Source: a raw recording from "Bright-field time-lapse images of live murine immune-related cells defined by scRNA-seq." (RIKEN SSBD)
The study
The depositors filmed single live mouse cells in bright field, then isolated each with an automated cell picker and profiled it by single-cell RNA sequencing, which gave its type. One set covers three cell lines (T cell, leukemia, hematopoietic progenitor); the other covers primary CD4+ T, CD8+ T and B cells from blood.

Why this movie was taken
It is one of many recordings in a collection pairing label-free movies with sequencing-defined cell types; it was not chosen for a particular event. The cell was typed as the leukemia line; the three lines were apparently imaged as a mixture (inferred from the file name). Nikon Ti2-E, 20x objective, one focal plane, 30 frames 1 min apart, 0 to 29 min. Grey level is optical contrast and depends on focus; there is no fluorescent marker. The field is a 32 x 32 µm crop, enlarged 4x to 0.08 µm per pixel, so fine detail is limited. The crop appears to be re-centred in each frame (inferred), so travel across the dish cannot be measured, and parts of the cell may lie outside it. Any other cell in view is of unknown type. No treatment or control is recorded; medium, temperature and substrate are unknown.

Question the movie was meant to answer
No specific question is recorded for this movie; viewed neutrally, what are the shape, texture and outline of this cell, and do they change over 29 min?

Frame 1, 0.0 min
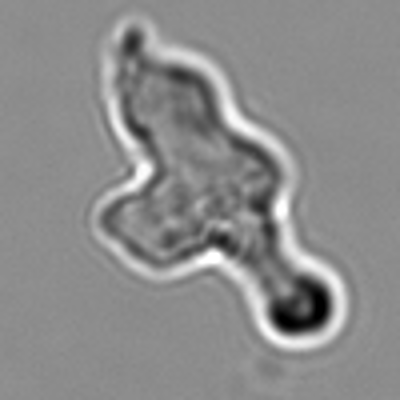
This is a single mouse leukemia cell, typed afterwards by sequencing, and it is already strongly polarized rather than resting as a sphere. In blood-derived cells generally, shape is set by the actin cortex under the membrane: branched actin pushes lobes outward, while myosin II contracts the flanks and rear, often gathering cytoplasm into a knob-like tail, the uropod. The recording applies no known stimulus, so it asks only how this cell's shape and texture behave over 29 min.

Here the cell stretches almost 30 µm from tip to tip, with a broad, flattened body drawn into blunt lobes and concave waists between them. Its upper lobe is smooth and even in texture, as expected of thin, organelle-poor cytoplasm, whereas granules, probably organelles and vesicles, crowd the body near a narrow neck. That neck ends in a compact, rounded knob about 5 µm wide, whose strong contrast suggests it is thicker or lies at a different focal height than the body. This arrangement fits a migrating cell with the knob as its uropod, but one frame cannot show direction; a bleb or an attached small body remains possible. A small dense tip at the opposite end may be a retracting protrusion or an adhesion point.

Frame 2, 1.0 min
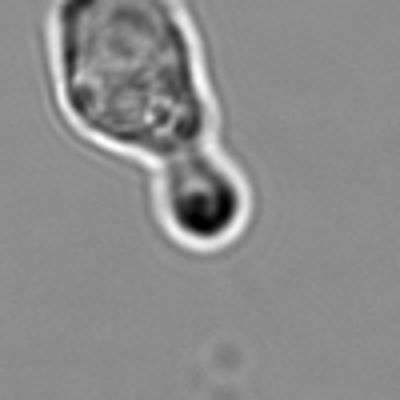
The cell is drawing its knob in toward the body and smoothing its flank within a minute, which fits actomyosin contraction at the rear. The neck has shortened by roughly 3 µm, while the knob keeps its width of about 5 µm and its strong contrast. The side lobe beside the neck is gone, leaving a rounded, blunt base. Granules still crowd next to the neck, and a faint round structure in the body is possibly the nucleus.

The knob follows the body through a continuous neck, so this strengthens the uropod reading and weakens that of a loosely attached small body; a bleb being pulled in is still possible. Contraction probably squeezes cytoplasm forward, away from the knob, but the far end now lies outside the crop, so I cannot tell whether it is protruding or whether the whole cell has shortened. For the same reason, the cell's shift within the crop cannot be read as migration.

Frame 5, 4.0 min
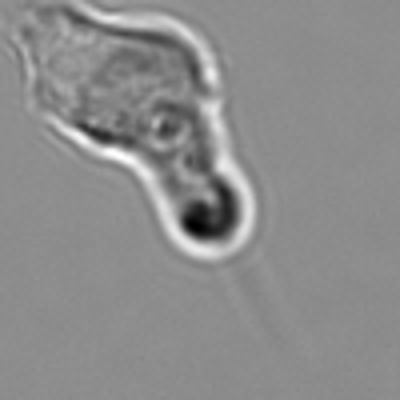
The cell keeps its rear pole while the rest of its body is remodelled, as expected if the cortex contracts and relaxes locally within minutes. The knob first sits tight against the blunt base behind a sharp constriction. The body then narrows, and by 4 min it tapers smoothly into a wider neck, suggesting that the constriction has relaxed. Granules, including a ring-like body that may be a vacuole, stay at the neck's entrance, and the knob remains dense and similar in size, so its contents have not visibly emptied into the body.

A faint strand, roughly 6–10 µm long, now trails from the knob. It is clear from 2 min, but a barely detectable line in the same place at 1 min suggests that it was already there. It is probably a retraction fibre or membrane tether left on the substrate, which would support the uropod reading, although an extending thin process is possible. Opposite the knob, the body now flares into a low-contrast, thin-looking edge, possibly a protruding lamella. This fits a front–rear axis, but migration itself cannot be measured.

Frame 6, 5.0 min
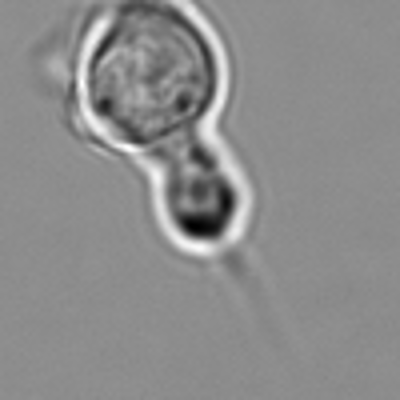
The cell has pulled its flared body in and rounded it up within a minute, probably because cortical actomyosin tension now outweighs adhesion and protrusion. The body is now about 11 µm wide with a strong, smooth rim, which fits a thicker shape, although a focus shift could add contrast. The broad flare at 4 min was therefore short-lived, at least in this region; faint thin edges along one flank may be remnants of it, or a lamella outside the focal plane.

A sharp, angular line now crosses the base of the mottled body and separates it from the neck. On both flanks this line runs into the body's own rim, so it is probably the lower edge of the rounded body bulging over the neck. A nucleus that nearly fills the body could also contribute, but no separate nuclear border can be seen. The ring-like body has left the neck's entrance, and a similar one now lies in the knob, so it may have moved rearward, though at 1 min spacing I cannot be sure it is the same one. The strand still trails from the knob, now with a denser base, so the rear pole outlasts the rounding.

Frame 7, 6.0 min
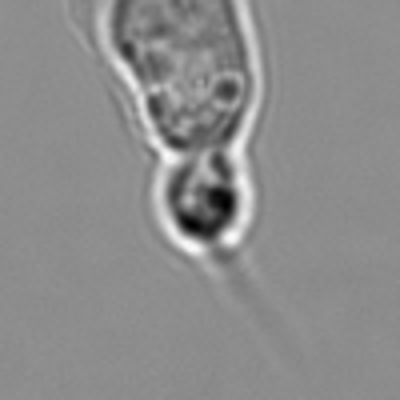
The cell has largely undone its rounding within a minute: the body is now long and straight-flanked, tapering to a rear that sits directly on the knob. Probably the cortex relaxed, or the unseen front pulled forward again, so the 5 min rounding looks like one phase of a fluctuating shape. The roughly 3 µm neck has almost vanished, leaving a sharp crease. A rod-like granule that lay in the neck now sits at the knob's entrance, which suggests the body base and knob drew together and fits renewed rear contraction.

The angular line across the base can no longer be traced. It went as the rounding went, which fits the edge of a rounded body better than a nuclear border, though a nucleus that moved or deformed is not excluded. A ring-like body about 2 µm wide now lies in the body. It may be a dark spot already there at 5 min, so the suggested rearward vacuole movement is doubtful. The strand persists, still anchored at the knob's tip.

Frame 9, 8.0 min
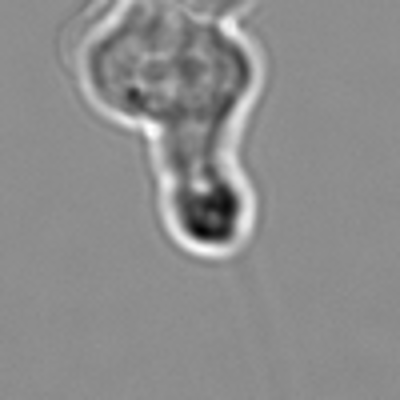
The cell is again separating its bulky body from its rear knob, reversing the close packing seen at 6 min. At 7 min the body still tapers straight into the knob. By 8 min its base has withdrawn behind sharp shoulders, leaving a neck about 4–5 µm long, while the body has bulged to roughly 14 µm wide. The cortex around the rear probably tightened and pushed the nucleus and cytoplasm forward while the knob lagged, although a pull from the unseen front would also draw out a neck. A second indentation opposite the knob suggests contraction there too, with a thin, low-contrast region beyond it.

Two dark patches inside the bulge could be nucleoli, but no nuclear border is clear, and the ring-like body can no longer be identified. The knob stays dense. Its strand swings closer to the cell's long axis, loses its dense base and fades, so it has probably thinned or moved out of focus; a pivoting strand also suggests a flexible tether rather than a fixed rod.

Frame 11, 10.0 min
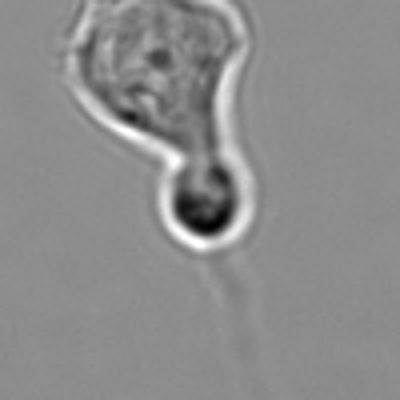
The cell briefly spreads one flank and then closes its body back toward the rear knob, continuing the cycle of stretch and shortening. At 9 min the neck is still about 4 µm long, and the flank thins into a low-contrast sheet with parallel ridges, probably an actin-driven lamella with ruffles. By 10 min this flank is smooth and strongly outlined, and the body slopes straight to a sharp crease at the knob. Renewed cortical tension probably withdrew the sheet and pulled the body base over the neck; cytoplasm flowing back into the neck could also widen it.

The knob keeps its width, but its dense contents now lie mainly toward its tip, while paler cytoplasm, continuous with the neck, reaches inside. One dark spot, about 1.5 µm wide, persists in the body; it may be a nucleolus or an organelle. The tether shows more clearly again, so its earlier fading was probably defocus rather than thinning.

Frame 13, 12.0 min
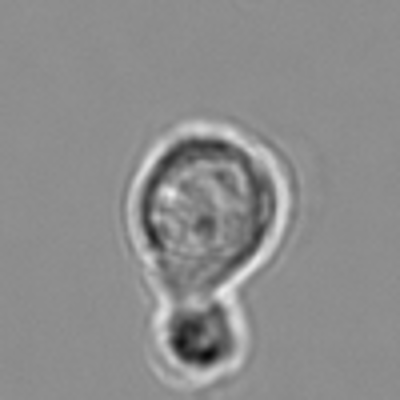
The cell has pulled its front in and rounded its main body while keeping the rear knob, so cortical tension is now probably outweighing protrusion and adhesion at the front. At 11 min the body still runs out of view, with a sharp shoulder on one flank; by 12 min the whole cell fits in the crop, about 20 µm long against almost 30 µm at the start. The far end is a smooth arc with no clear lamella, so this is true shortening, though detachment from the substrate could also cause it.

Rounding reveals a roughly circular compartment about 8 µm wide, with a faint border on its knob side that merges elsewhere with the body's thick rim. This may be the nucleus, with a cone of cytoplasm between it and the knob. A dark spot like the one at 10 min falls inside its outline, so a nucleolus remains possible, but in a single focal plane a vesicle above or below would look the same. The knob is more angular and mottled, with a thin membrane fold or small bleb at its edge, although defocus may contribute. Its tether, still present at 11 min, now falls mostly outside the crop.

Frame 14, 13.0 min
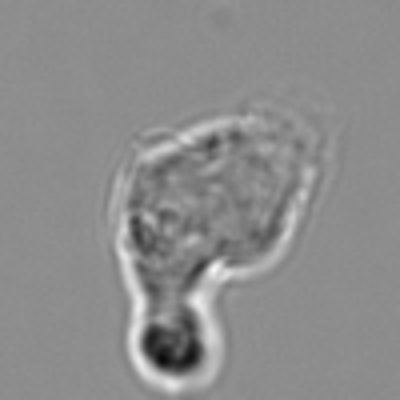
The cell has resumed spreading within a minute of rounding up, now sideways relative to its rear knob. Branched actin is probably pushing out a new front at the far corner of the body, where the sharp rim dissolves into faint ripples that fit a thin, ruffling lamella. The body widens from about 13 to 15–16 µm and its thick dark rim weakens, as expected if it flattens, though a focus shift could contribute. Since the cell re-spreads so soon, the 12 min rounding looks like a transient contraction rather than lasting detachment.

One flank now bulges over a sharp notch, and a short neck reappears, so the cortex probably still constricts the rear while cytoplasm shifts toward the new front. A small arc at the opposite corner may be a bleb or membrane fold. The circular nuclear border is no longer traceable, probably because the nucleus deformed or left focus. The knob is smoothly rounded again and its edge fold is gone, so that feature was short-lived.

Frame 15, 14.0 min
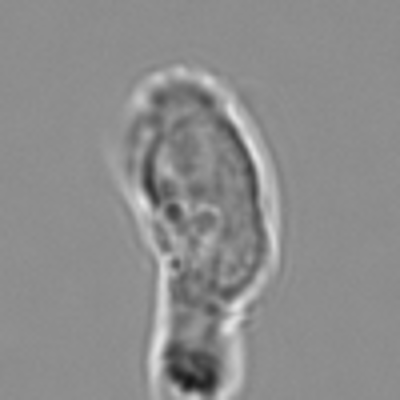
The cell has redirected its spreading from sideways to along its front–rear axis, so the lateral front proposed at 13 min did not last. The body has narrowed from about 15–16 to 11 µm, while the whole cell has lengthened from roughly 23 to more than 27 µm. Cortical tension along the flanks probably squeezed cytoplasm toward the far end, where a blunt, rounded cap now replaces the faint ripples; actin-driven protrusion there could also have stretched the cell. A thin fold beside this cap may be a remnant of the lamella or a new ruffle.

The neck has widened to about 4 µm and its notch is shallower, so the rear constriction has probably partly relaxed. Granular cytoplasm reaches the neck's entrance, and a dark spot and a ring-like body, probably vesicles or vacuoles, lie just ahead of it, although focus may have helped reveal them. The knob's contents remain dense toward its tip, so the rear keeps its identity as the front changes direction.

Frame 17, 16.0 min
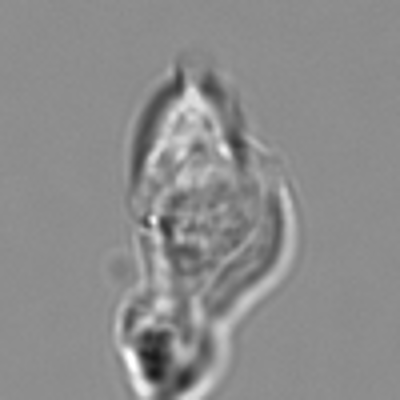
The cell renews its front and then twists or tilts it while keeping its rear knob, so protrusion and contraction are still competing. At 15 min the blunt cap is replaced by a pointed front with a faint edge on one side. Behind it a sharp arc marks off smooth cytoplasm, some 7 µm deep. Actin probably pushed out a lamella ahead of the organelle-rich body, although a bleb with the arc as the old cortex is possible.

By 16 min this front tapers to a cone with converging folds. Its edges change from bright to dark, so it may have lifted off the substrate, and its true outline is uncertain. One flank bulges with smooth cytoplasm beside a mottled compartment, probably the nucleus, whose border narrows toward the neck. The neck widens to about 6 µm and the knob spreads slightly, its dense contents now split by paler material, which suggests a relaxed constriction and some cytoplasm entering the rear. The round spot prominent at 15 min is lost, but dense granules remain at the opposite flank.

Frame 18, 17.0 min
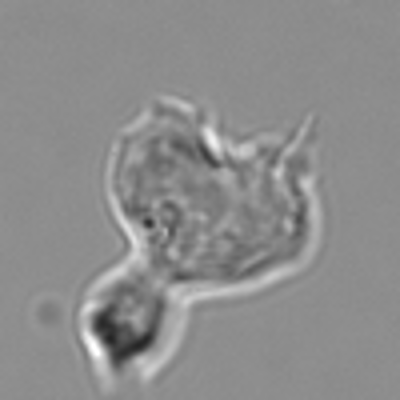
The cell has replaced its narrow, cone-shaped front with a broad, two-lobed one within a minute, so the 16 min cone was a brief state rather than a stable leading edge. The body widens from roughly 13 to 17 µm and shortens along its old axis, and its texture becomes more even, as expected if it flattens back onto the substrate. Branched actin is probably driving both lobes, while the sharp notch between them may be a membrane fold or a local contraction left from the cone. A thin, straight process about 5 µm long projects beside the second lobe, possibly a filopodium, a retraction fibre or a ruffle seen edge-on.

At the rear, the neck tightens from about 6 to 4 µm, which suggests renewed cortical constriction. The knob's dense contents again line its tip, with paler cytoplasm toward the neck. A dark spot and ring-like bodies, probably vesicles, collect just ahead of the neck, but the supposed nuclear border is no longer traceable.

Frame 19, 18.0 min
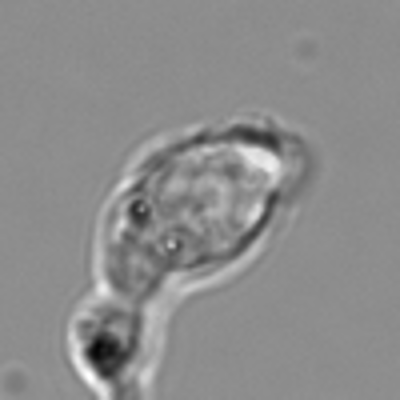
The cell has withdrawn its two-lobed front within a minute and gathered into a compact oval in line with its rear knob, so this was another short-lived spreading phase. The body narrows from about 17 to 10 µm, and both the notch and the thin process are gone, which favours a brief fold and a ruffle or filopodium over lasting structures. Actomyosin tension probably pulled the lobes in and thickened the body, as its heavy rim suggests, although bright centres in two granules show that focus may also have changed.

A smooth, low-contrast cap 2–3 µm deep remains at the far end, beyond a sharp border; it may be a small lamella or a bleb. A mottled oval fills most of the body, probably including the nucleus, while granular cytoplasm tapers behind it to a neck of about 3 µm. In the knob, dense contents have gathered into a ball near the tip, and a tail stub leaves it, so the rear pole again outlasts the front.

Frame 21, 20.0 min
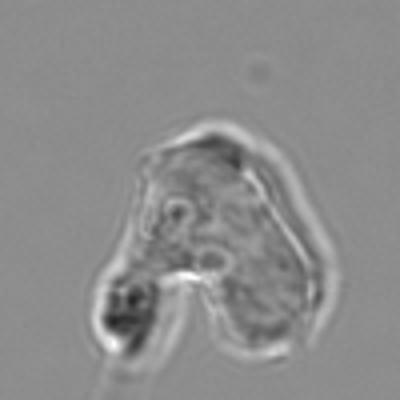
The cell starts a new front and then redirects it, so that by 20 min its body curves into a U beside the persistent rear knob. At 19 min the compact oval opens into a pointed front and a rounded side lobe, with a thin process about 4 µm long at the notch between them, much like the 17 min arrangement. Within the next minute the point and process are gone, and a blunt lobe roughly 9 µm wide reaches back alongside the knob. Actin-driven protrusion probably shifted to this flank while cortical tension withdrew the point, though the body could also have swung or folded. A narrow margin along the outer flank may be a lamella or membrane fold.

The constricted neck has shortened and widened, but the knob keeps its dense contents and tether. The two bright-centred granules are probably the two rings now seen in a similar arrangement, so earlier "granules" and "ring-like bodies" may be the same vesicles or droplets at different focus.

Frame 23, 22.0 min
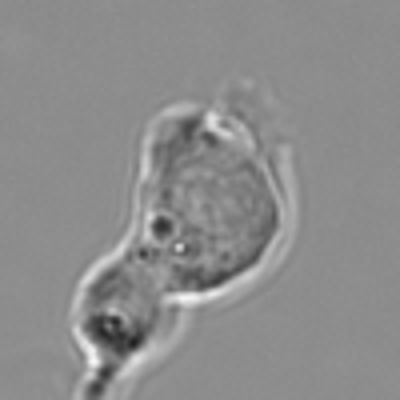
The cell withdraws the side lobe and then opens its rear, so the knob now shares more cytoplasm with the body. At 21 min the U-shape has given way to a roughly triangular body with a pointed, thin-edged front, pinched off at a tight crease. A faint tuft at one corner may be a bleb or what remains of the lobe. By 22 min the point is gone and the body is an oval about 11 µm wide, with a folded tip and a wispy, perhaps ruffling, sheet beyond it.

Cortical tension probably squeezed the body while the rear constriction relaxed. The neck widens from about 3 to 5 µm, and the knob swells from 5 to about 7 µm as pale cytoplasm fills its body side. Its dense contents are confined to the tip, and dark beads extend into the tail, which now looks like a cytoplasm-containing process rather than a bare membrane tether. Vesicles gather at the neck's entrance, which fits rearward flow, though focus affects their appearance.

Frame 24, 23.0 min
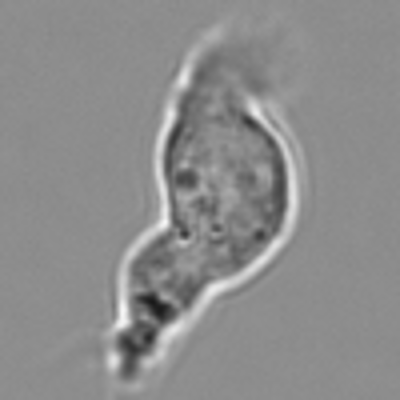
The cell stretches along its axis and continues to open its rear, so body and knob now form one tapering tube. At the far end, the folded tip and wispy sheet give way to a low-contrast extension about 5–6 µm long, sharp along one flank and blurred on the other. This is probably a new actin-driven lamella, partly lifted out of focus. The neck widens from about 5 to 6–7 µm, leaving a notch on one flank and a gentle bend on the other, which suggests that cortical constriction relaxed further.

The rear's dense contents are now drawn out lengthwise, with a dark bar ahead of a beaded cluster that continues into a short, thick tail. Knob and tail are therefore blending, perhaps as the tail retracts into the cell. Small vesicles remain at the neck's entrance, but the largest dark one, about 2–3 µm from its neighbours at 22 min, now probably lies some 4 µm ahead of them. Its distance from the dense rear contents grows from about 9 to 12 µm, so the vesicles did not visibly travel rearward, which weakens the rearward flow suggested at 22 min.

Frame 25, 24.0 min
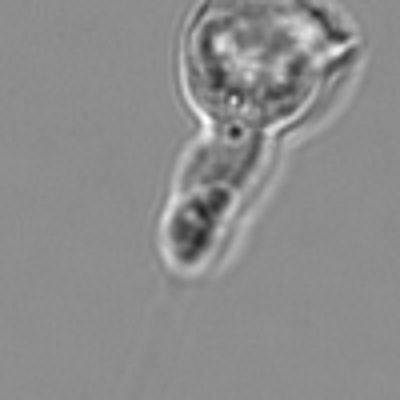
The cell tightens its rear boundary again within a minute, so the open, tapering tube of 23 min was another transient relaxation. A ring of cortical tension has probably re-formed where one flank was notched: the neck narrows from 6–7 to about 4–5 µm, and the rear becomes a narrower cylinder of similar length, roughly 12 µm. Ahead of it the body's base is rounded and strongly mottled, which fits a thicker, contracted body, although a focus change probably adds contrast. A sharp corner with a bright crease suggests a membrane fold or ruffle. The front lies outside the crop, so the fate of the new lamella is unknown.

The thick tail is gone and the rear ends in a smooth, rounded tip filled with dense contents, which supports its retraction into the cell; only faint, thin strands still trail. One dark vesicle now sits in the neck, with a bright-centred one just ahead. It may have moved rearward, or the constriction may have closed around it.

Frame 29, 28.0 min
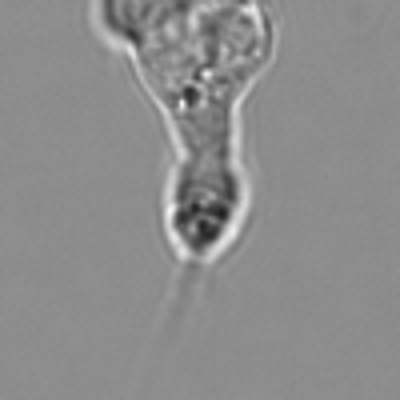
The cell spreads sideways once more, then pulls that lobe in and draws its rear into a long neck, repeating its cycle of brief fronts over a stable rear. By 25 min the contracted body has opened into a broad lobe reaching out of the crop, with a more even texture that fits flattening. The lobe rounds off over the next minute. At 27 min the body is about 11 µm wide with a creased flank, and by 28 min it tapers like a funnel into a neck nearly 4 µm wide. Cortical tension probably withdrew the lobe, while pull from the unseen front against a lagging or adherent knob stretched the rear.

Vesicles stay on the body side of the neck throughout, so the rearward movement considered at 24 min did not continue into the knob. The knob's dense contents rearrange but remain packed toward its tip, now pointed and continuous with a thicker-looking tail. This suggests tension on the tether or renewed tail extension, although focus could also make it clearer.

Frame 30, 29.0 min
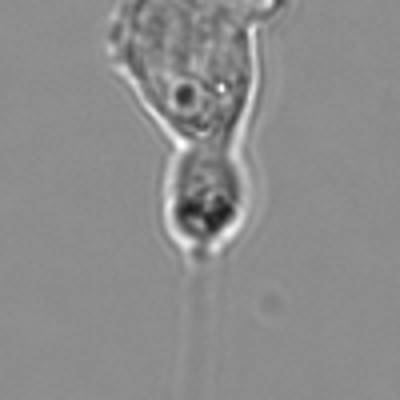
The cell relaxes the long neck of 28 min within a minute. Body cytoplasm now fills the upper neck, leaving a short waist about 3.5 µm wide at the knob. The dark, ring-bordered vesicle stays about 9–10 µm from the knob's dense contents, so the neck probably filled and widened rather than the whole body being hauled back. A curved granular structure has appeared just ahead of the waist, where tightened cortex may be holding it out of the knob. A thin fold or small bleb on one flank and a lobe on the other suggest continued remodelling, but the front is out of view.

The knob's tip rounds up again and its tail, now fainter, swings into line with the axis behind a short dark stub. This fits a flexible tether under changing pull; its thickness at 28 min was probably partly focus.

Over 29 min the cell repeatedly built and withdrew brief fronts while its dense, tethered pole persisted. This supports a stable uropod-like rear, although migration and molecular identity remain untested.

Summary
This leukemia cell behaves as a polarized, probably amoeboid cell: a changeable body joined by a flexible neck to a lasting rear knob. At 0 min it is nearly 30 µm long, lobed and already carries the knob. Its body rounds at 5 min, elongates by 6 min, and rounds again at 12 min, when the whole cell is about 20 µm long. It then spreads sideways at 13 min and stretches along its axis at 14 min. Short-lived fronts follow at 15–17, 19–20, 23 and 25 min, most visibly withdrawn within one or two minutes. Branched actin probably drives the fronts while actomyosin tension withdraws them and gates the neck, which opens at 22–23 min and tightens by 24 min. The rear keeps its dense contents throughout, often packed toward the tip. A trailing strand is clear from 2 min, probably present by 1 min, and seen repeatedly until 29 min. By 29 min the neck is a short waist. Neither actin, myosin nor migration was measured.

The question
The movie answers this partly. The outline clearly changes, from lobed (0 min) to bulging (8 min), elongated (14 min), oval with a swollen knob (22 min) and funnel-shaped (29 min), yet the body–knob polarity persists. Texture is uneven: granules and vesicles collect near the neck, dense material fills much of the knob, and thin front regions look smoother. Much of the texture change could be focus, since the same vesicles seem to alternate between rings, dense spots and bright-centred granules, and the knob's own contrast is weaker from 12 min on. No nuclear border could be followed. At 1–11 and 24–29 min the view is centred on the knob and the front leaves it, so full length, area and travel cannot be followed. Among three other leukemia cells in the collection, one made a similar knob with a trailing strand for roughly 13 min and then lost it, one made only brief lobes or blebs, and one stayed rounded. The shape is therefore within the line's range, but its persistence here is not typical of these few cells.

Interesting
1. The knob keeps its dense contents while fronts come and go. This could be a uropod holding clustered organelles, as lysosomes do in the uropod of migrating dendritic cells [PMC8184920]; I am fairly confident that the pole persists, less so of its identity. Staining for CD44 and phosphorylated ERM proteins, which mark the T cell uropod [PMC2808253 for CD44 and ERM], plus mitochondrial and lysosomal dyes, would test it.

2. The neck opens and closes within minutes, and at 22 min pale cytoplasm fills a swollen knob, while vesicles mostly stay on the body side. A contractile ring might act as a size-selective gate; I am moderately confident of the narrowing, but the gating is a guess. Myosin light chain imaging, blebbistatin and photobleaching recovery across the neck would test it.

3. The strand pivots, and at 22 min the tail holds dense beads. It could be an adhesive tether anchoring the rear, whose angle changes as the cell turns, or a process that sheds or retrieves cytoplasm; confidence is low because focus alters its thickness. A membrane dye with z-stacks, adhesion-site imaging and laser cutting of the strand would separate these possibilities.

